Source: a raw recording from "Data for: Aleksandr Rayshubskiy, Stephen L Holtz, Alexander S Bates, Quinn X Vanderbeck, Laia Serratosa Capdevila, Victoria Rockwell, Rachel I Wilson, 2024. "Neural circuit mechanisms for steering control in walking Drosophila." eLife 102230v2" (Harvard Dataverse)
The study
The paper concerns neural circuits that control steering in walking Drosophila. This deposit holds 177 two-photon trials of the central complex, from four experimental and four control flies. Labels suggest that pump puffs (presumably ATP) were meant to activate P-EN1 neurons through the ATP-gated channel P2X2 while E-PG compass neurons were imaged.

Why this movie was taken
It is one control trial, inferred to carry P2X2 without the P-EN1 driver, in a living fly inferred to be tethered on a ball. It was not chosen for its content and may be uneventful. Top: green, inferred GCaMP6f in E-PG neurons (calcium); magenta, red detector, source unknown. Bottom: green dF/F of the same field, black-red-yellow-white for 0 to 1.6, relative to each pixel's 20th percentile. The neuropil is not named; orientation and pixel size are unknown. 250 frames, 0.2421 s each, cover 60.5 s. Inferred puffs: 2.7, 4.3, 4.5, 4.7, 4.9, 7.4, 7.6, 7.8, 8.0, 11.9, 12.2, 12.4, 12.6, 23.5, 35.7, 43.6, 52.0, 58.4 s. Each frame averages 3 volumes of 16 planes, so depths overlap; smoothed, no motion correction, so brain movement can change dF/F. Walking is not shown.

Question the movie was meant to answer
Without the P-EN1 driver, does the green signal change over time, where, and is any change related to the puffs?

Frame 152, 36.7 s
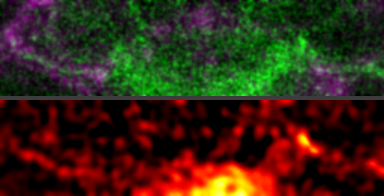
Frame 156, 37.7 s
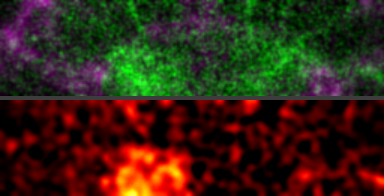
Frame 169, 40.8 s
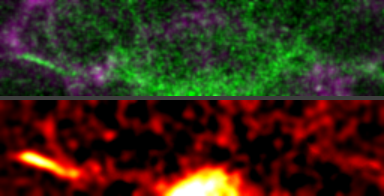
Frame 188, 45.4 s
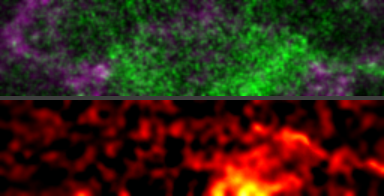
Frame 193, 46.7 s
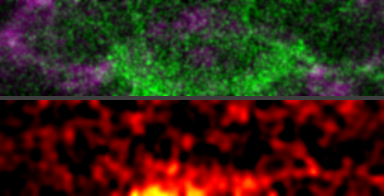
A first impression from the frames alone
One neurite fires strongly in a single midline episode but barely in other bumps near the same place, and outlasts the patch. Frames: the process saturates dF/F at 40.8 and 41.3 s and is still bright at 43.0 s, when the midline patch has shrunk to an edge spot. At 41.3 s the GCaMP6f line appears to run on toward the lower arc. At 17.0, 50.8, 51.8 and 56.9 s patches lie at or very close to the midline, yet the process stays dim, and it is only faint at 36.7 s. Established: E-PG axons leave the ellipsoid body for the bridge and gall. Inference: it may be one or a few E-PG axons with very narrow heading tuning, with calcium that builds up only when the bump dwells (this visit lasts about 2 s). It could also be another labelled cell, or a state-dependent event. Simple co-activation with any midline bump does not explain the selectivity.

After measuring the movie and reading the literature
One compass fibre glows at one ring position
In one fly, one thin nerve fibre lit up strongly once, and clearly but weakly twice, when the moving patch of compass activity reached one particular part of the ring, as expected of a direction-tuned compass neuron.

What could not be tested comes first. There are no single planes, no heading and no second movie of this fly. Continuity of the fibre is therefore seen only in a projection of 16 planes, and cell identity rests on the label and known anatomy.

The fly's compass is a ring of E-PG neurons, each with input in one wedge of the ellipsoid body and outputs in the bridge and gall. In this trial the bright patch sweeps the lower arc about 18 times, and one thin process at the left of the field flares strongly once.

The flare is real: 17 robust deviations above baseline at frame 171, with nearby background never above 2.8, at most half a pixel of shift and steady landmarks. The fibre is visible throughout the movie. Subtracting quiet frames shows a line with a dim fork that stays above its flanks until it merges with the patch. A map seeded on the process picks out this line and one arc position. It looks like one neuron or a few of one wedge.

The claim that the fibre ignores nearby bumps needs correcting. The bumps called midline at 17, 51 and 57 s lay at x 225-238; the fibre prefers x 188-194. Of 18 episodes, three gave clear responses (5.8, 36.7 and 41 s), two were marginal (13.1, 56.9 s) and the others tested were lost in noise. Position preference survives removal of the big event (r=0.58, null max 0.20) and, weaker, of all four (0.38, null max 0.26). It also appears in a wedge region off the neurite's path (0.51), so it is not merely the fibre correlated with itself. Size follows integrated local signal (r=0.96; 0.76 without the big event).

Some results speak against a simple account. At 49.5-53 s the local signal was as large as at 5.8 s, yet the response was weak. A linear fit predicts only 2.1 of the observed 6.4, although squaring the input with a decay gives about 4.8. The process falls to half 0.7 s after the patch but also starts later and ends with it; the lag is not secure without the big event. Averaging over depth dilutes neuropil more than an isolated fibre and GCaMP6 is nonlinear, so either could produce the excess.

In five other movies no equally clean fibre appeared; one shows processes tied to part of the ring, three are ambiguous and one drifts. The source paper's passages treat eight ring sectors only. What remains new is one example, in one fly, of expected compass-cell behaviour.

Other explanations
1. Brain or focus movement: against, shift at most 0.5 px, landmarks and red steady, fibre always visible, distant segments brighten together. Depth shift cannot be measured directly. About 3%.
2. A different labelled cell, for example an EL columnar cell (reaches the gall surround), or several overlapping fibres in the projection: shape cannot exclude it; the driver favours E-PG. About 12%.
3. Puff response: nearest earlier logged puff is 35.7 s, 4.7 s before onset; 43.6 s falls in the decay. About 2%.
4. State-dependent burst or axonal gain change beyond local bump activity: the 2.1 vs 6.4 shortfall and the weak response at 49.5-53 s leave room. About 8%.
5. Tuning narrower than the bump: not shown. Correlation exceeds half its peak over about 45-50 px of arc (x about 168-215) and the ring is cut off, so no angle can be given.

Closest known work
Nearest: PMC5440168 (passages read): E-PG cells have one EB wedge and bouton-like outputs in bridge and gall; single-cell morphology shown; bump about 100 degrees wide; E-PGs imaged in the gall while P-ENs were activated in dissected brains. Same: anatomy and wedge-local activity. Left over: one putative E-PG neurite followed during spontaneous bump movement, in one fly. Others, passages read: PMC9477501 one wedge per EPG, recurrent gall links, anatomy only; PMC6664352 nonlinear GCaMP6, graded axonal calcium, mammalian; PMC12279373 source, population bump only. Seen as hits, not opened: PMC10881393, PMC6386519, PMC6150698.

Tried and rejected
Brain shift, clipping, duplicate frames: rejected. All-or-none firing: rejected by the 5.8 and 36.7 s responses; 13.1 s, which I first counted, is only marginal. Circularity from the cell's own arbor: tested with a region off its path, tuning remains (r 0.51). Leaky integration alone: improves fit (r 0.75 to 0.86) but misses the peak. One-frame lag: right tract best at zero lag, left lag not secure without the big event. An earlier difference image of 36.2-37.2 s shows the fibre dark because its reference frames included the start of the big event; the flank-subtracted trace replaces it. Strict replicate in other flies: none. Searches found no imaged single E-PG axon.

